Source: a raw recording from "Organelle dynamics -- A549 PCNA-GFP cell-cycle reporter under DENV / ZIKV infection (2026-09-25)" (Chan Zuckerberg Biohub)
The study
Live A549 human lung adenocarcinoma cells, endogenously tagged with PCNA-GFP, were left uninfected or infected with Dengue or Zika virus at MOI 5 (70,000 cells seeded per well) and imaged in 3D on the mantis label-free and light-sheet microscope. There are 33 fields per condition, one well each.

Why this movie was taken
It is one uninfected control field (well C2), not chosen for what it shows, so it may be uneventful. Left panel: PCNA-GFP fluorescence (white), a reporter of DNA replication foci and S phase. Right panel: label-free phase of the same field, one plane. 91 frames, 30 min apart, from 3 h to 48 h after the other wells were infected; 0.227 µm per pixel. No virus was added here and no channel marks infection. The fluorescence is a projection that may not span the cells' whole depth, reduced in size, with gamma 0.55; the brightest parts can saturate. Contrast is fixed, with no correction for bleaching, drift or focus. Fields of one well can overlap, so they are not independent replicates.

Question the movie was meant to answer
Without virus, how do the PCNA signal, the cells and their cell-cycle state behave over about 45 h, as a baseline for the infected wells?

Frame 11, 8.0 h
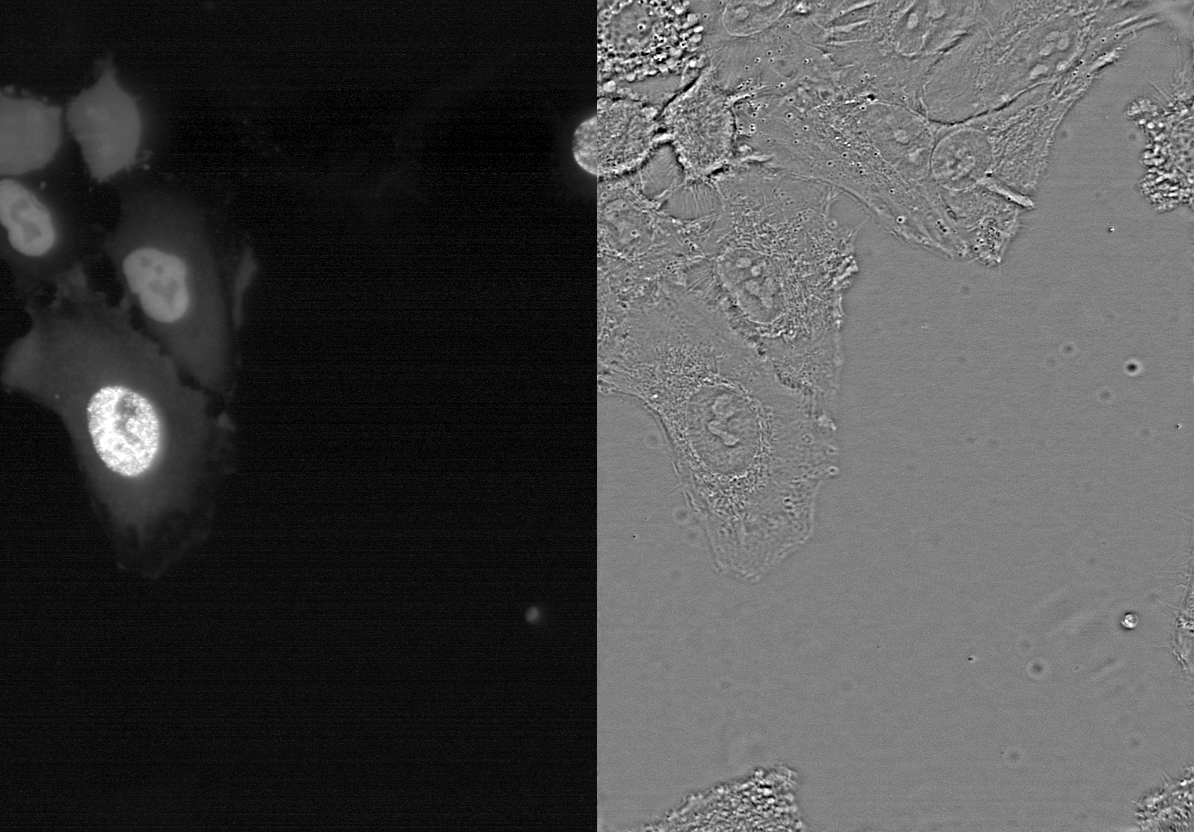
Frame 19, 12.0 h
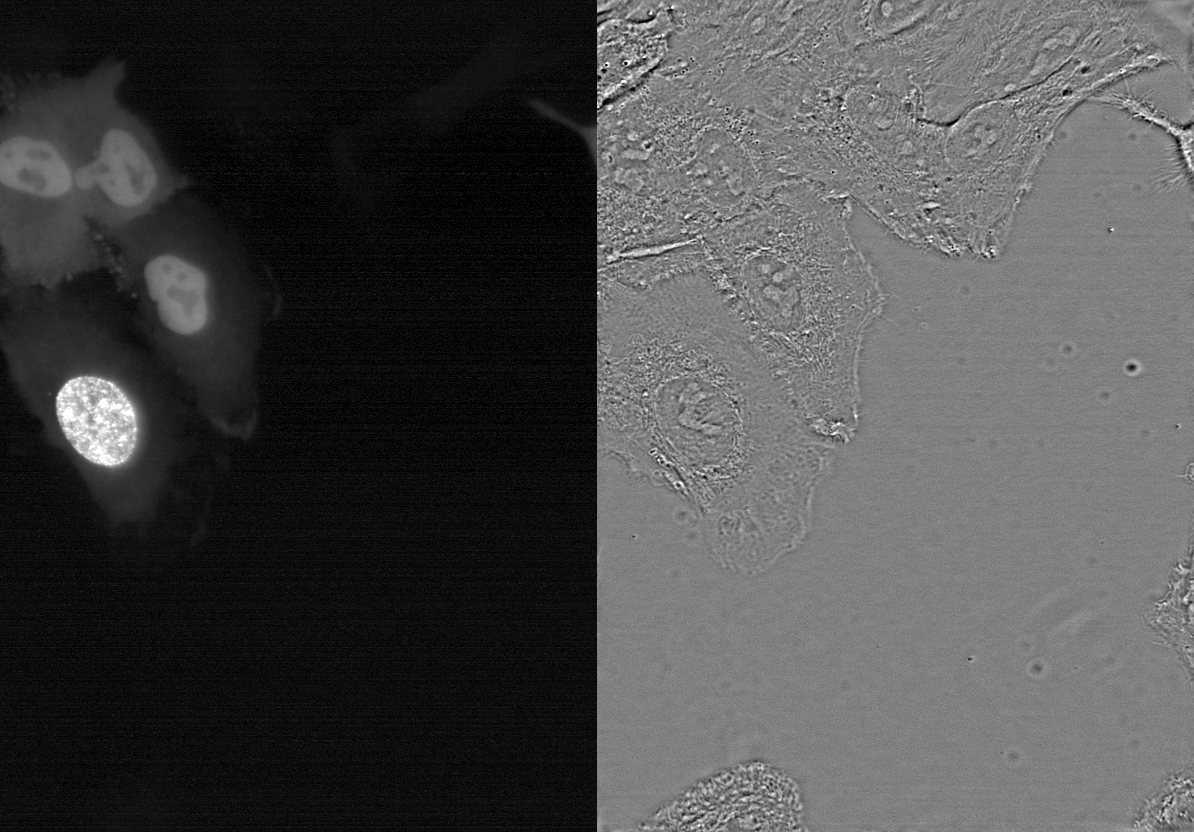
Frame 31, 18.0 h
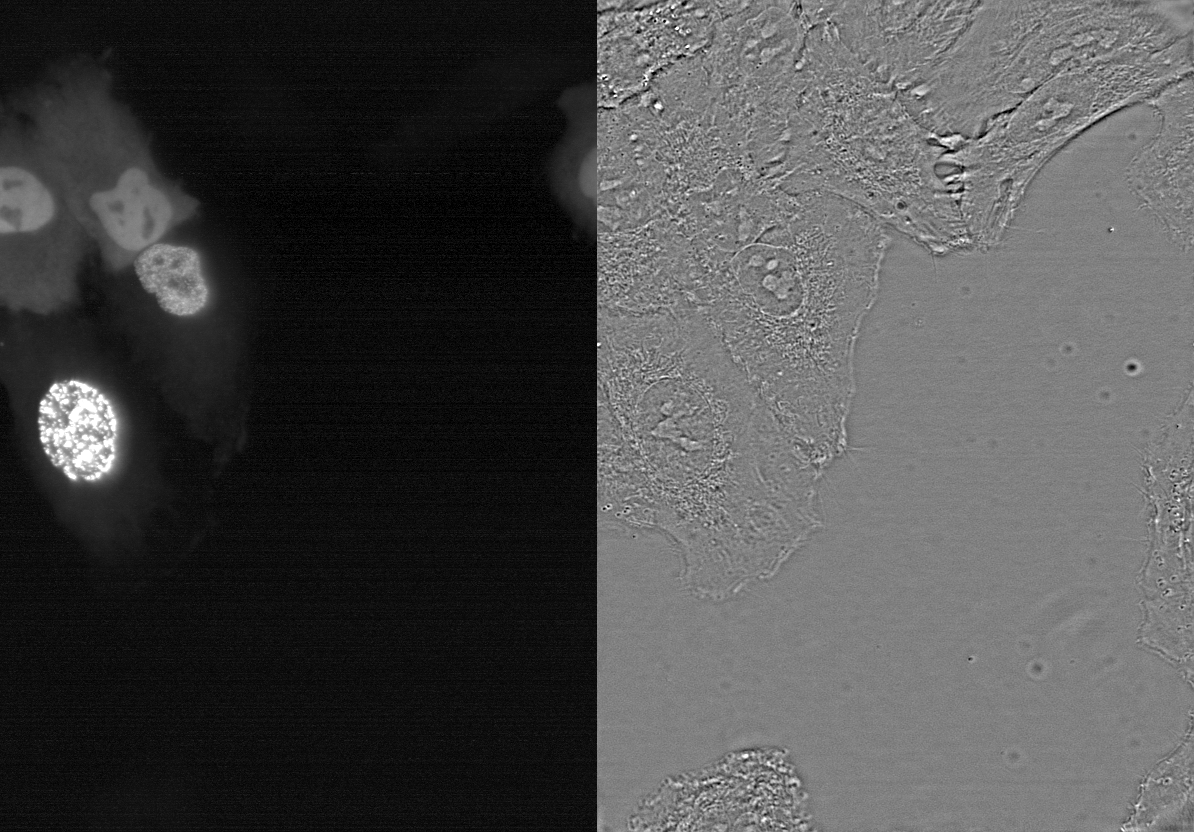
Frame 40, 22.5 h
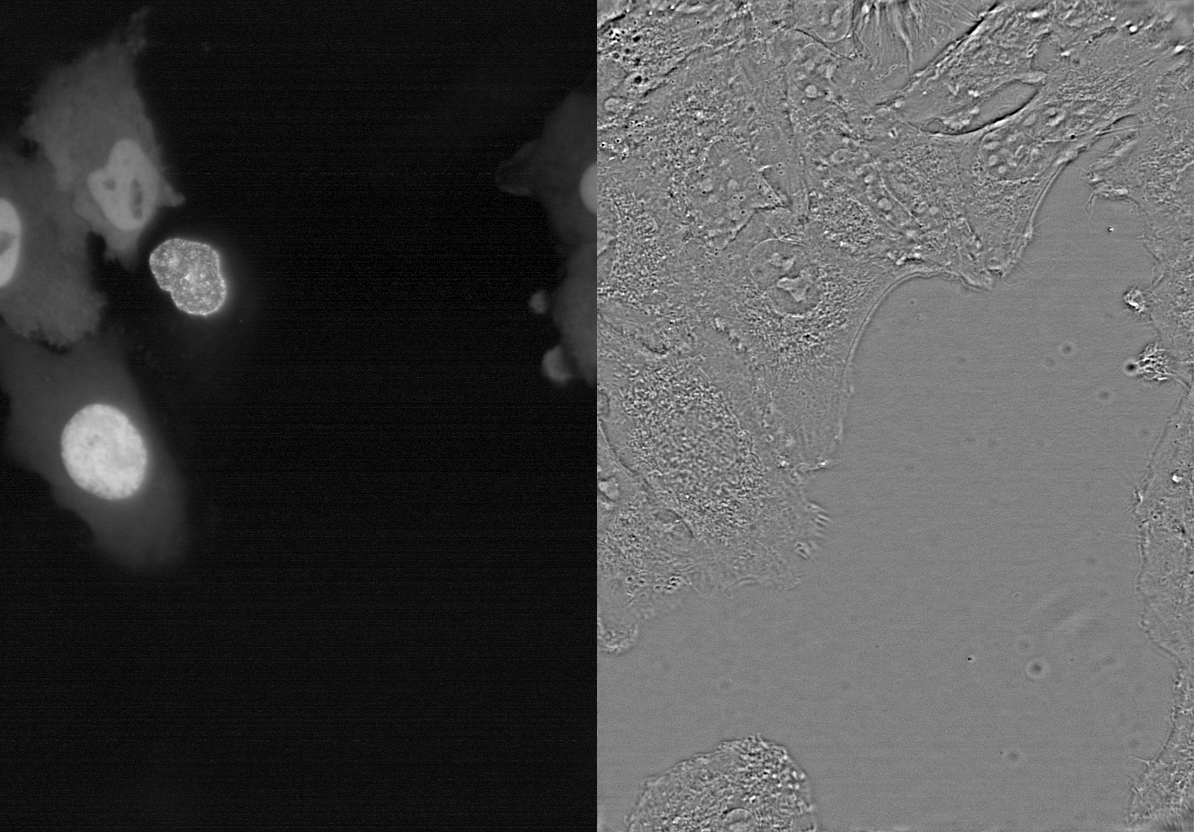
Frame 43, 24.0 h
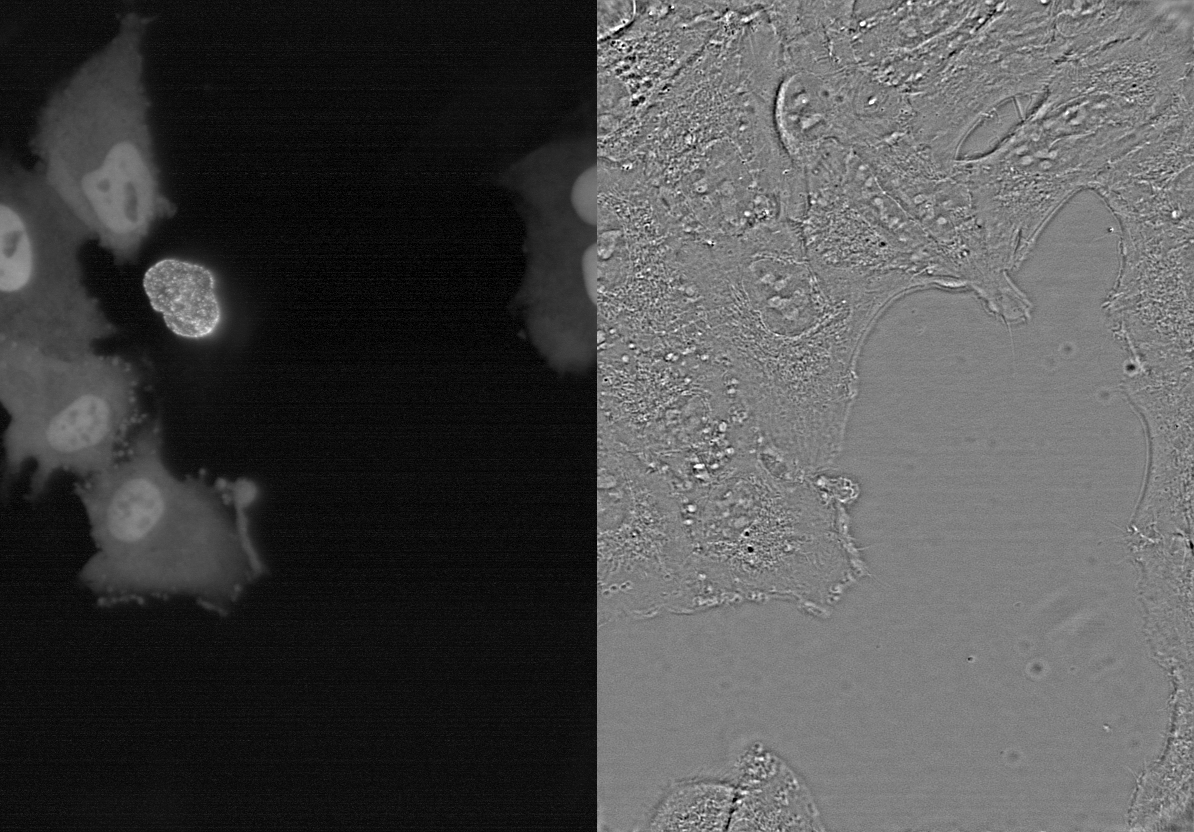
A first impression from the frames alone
Early-born daughters pause, while most later-born daughters replicate, despite growing crowding. Both daughters born by 8.0 h stay focus-free for about 40 h. The tagged cell followed at the opposite margin, possibly from the 13.5 h division, also shows no foci. Of four daughters born at about 23.5 and 31 h, three enter S phase within about 7.5 to 9.5 h. Cumulative light damage or contact inhibition alone would predict the reverse order. One guess is that mothers that replicated before or around the start carried stress from seeding or handling to their daughters. Family-specific differences are equally possible with so few lineages.

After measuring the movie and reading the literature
One paused cell pair; birth time unlinked
In this field two sister lung-cancer cells born early did not visibly copy DNA again while three of four later-born cells did, but hand tracking of 43 daughters in five fields of the same uninfected well showed no sign that early-born cells pause more.

The decisive tests cannot all be run here: the other control fields, other seeding delays and stains for p21 or damage are not available. What could be counted is birth time against S entry in five fields of one uninfected well.

After mitosis an A549 cell may replicate within several hours or stay out of cycle for a day or more. In the main movie both daughters born at 8.0 h stay focus-free for 40 h, and three of four born at 23.5 to 31.5 h enter S phase after about 7.5 to 9 h. A second measurement of the right early daughter over frames 14-91 found no foci, and the same disc found a replicating cell elsewhere. Free area falls from 0.47 to 0.01 meanwhile. The right-margin cell is weak evidence because its birth and much of its nucleus lie outside the frame.

The step to birth time is not supported. Two cells born before imaging replicated and divided in this field. Field 0027 runs the other way: 3 of 4 born at 9 to 11 h replicate, 2 of 4 born at 20.5 to 23.5 h. Over 43 daughters in 23 families, S was seen in 12 of 18 born before 20 h and 11 of 25 later, with follow-up censored; p is 0.17 to 0.86 over four cuts. Without the main movie the sign is opposite, later births being slower, p = 0.051 at one cut of four. That is not firm either.

The test has limits that count against a strong denial. Only six daughters were born before 12 h, 3 of which replicate, and a large effect at that cut would be detected in about a third of simulated runs. Lineages were read by eye and all fields come from one well, though no shared cells were detected between fields.

Inherited stress from mothers replicating around the start predicts arrested daughters from mothers in S at 3.0 h. They gave 14 of 18 replicating daughters. A version for mothers already past S rests on one family.

The best reading, at about 0.80, is spontaneous quiescence or long G1, differing between families, sampled by chance. PMC11876327 reports about 21% of A549 cells leaving mitosis with low CDK2, and PMC5364389 links the mother's S-phase damage, p21 and correlated sisters in RPE1. The paused pair is seen; quiescence, p21 and stress are untested. The projection may miss depth, but it is unlikely to hide many hours of foci in nuclei that stay visible. The dataset has no paper, and nothing new is established.

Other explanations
1. Stress from seeding or handling carried by mothers that replicated before or around the start (about 0.10). For: the mother of A looked G2-like at 3.0 h and 0 of 2 daughters replicated. Against: mothers in S at 3.0 h gave 14 of 18 replicating daughters, mothers in G1 gave 6 of 9 (states read by eye). Only a version for mothers already past S survives, on 1 family.
2. Later-born cells slowed by crowding or cumulative light (about 0.05 as an effect in the well; it cannot explain family A). For: 3/14 against 17/23 outside the main movie, p = 0.051, one of four cuts, uncorrected. Against: p = 0.17 with the main movie; families C and D. Crowding and light were not separated.
3. Missed foci, edge or projection artefact (about 0.03 for family A). The projection may not span the full cell depth, so foci outside it could be lost. But nuclei and nucleoli of A stay visible, neighbours in the same frames show foci, and S lasts about 14 h in two cells, so 28 or more consecutive misses per S phase would be needed. Contrast is fixed and nothing is averaged over time. The risk is real for the right-margin cell.
4. The birth-time pattern made by the excerpt: a small field edge-cropping families and a 48 h end that hides late S entry. This is part of the chance explanation, and follow-up was censored in the test.

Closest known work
Nearest: PMC11876327 (passages opened). A549 with mRuby-PCNA and a CDK2 sensor; about 21% leave mitosis with low CDK2, p21-dependent; replication stress can drive it in NSCLC lines. Same: cell line, PCNA, daughters that stay out of cycle. Different: molecular reporters; no birth-time analysis in the passages read. Left as new here: nothing established.

PMC5364389 (passages opened): RPE1; S-phase damage in the mother, p21, G1 arrest in the daughter (21% of G1 cells, G1 over 600 min); sister G1 lengths correlate (R = 0.53). Same mechanism as the reader's guess, but natural damage, not seeding.

PMC7018508 (passages opened): sister and cousin cycle-length correlations and censoring bias; different cells, no G0 test read.

PMC10359942 (abstract only): the mother's phase at glucose withdrawal decides daughters' quiescence; nearest to the surviving novel case, with a defined perturbation.

PMC5464964 (abstract only): endogenous PCNA reporter used to score quiescence.

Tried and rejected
Could not be run: tracking the other control fields, repeats with other seeding delays, p21, p53 or 53BP1 staining. The first segmentation returned nothing and was replaced by; its segments merge nuclei with bright cytoplasm, hence the disc check. Only four nuclei were measured; other S onsets were read by eye, not blind, to within about 1 h. The first table left out five late-born families; they were added in a check. A check used 41.0 h for the second S entry of family D, corrected to 40.5 h later. Fields sharing cells was tested by phase correlation at frame 31: peaks 8-13 for all 10 pairs against 425 for a known overlap, so no overlap was detected at that time. Dengue field 0115 not scored because infection confounds G1. Sandbox folders other6 and other7 were not used. Unfollowable edge cells were left out.

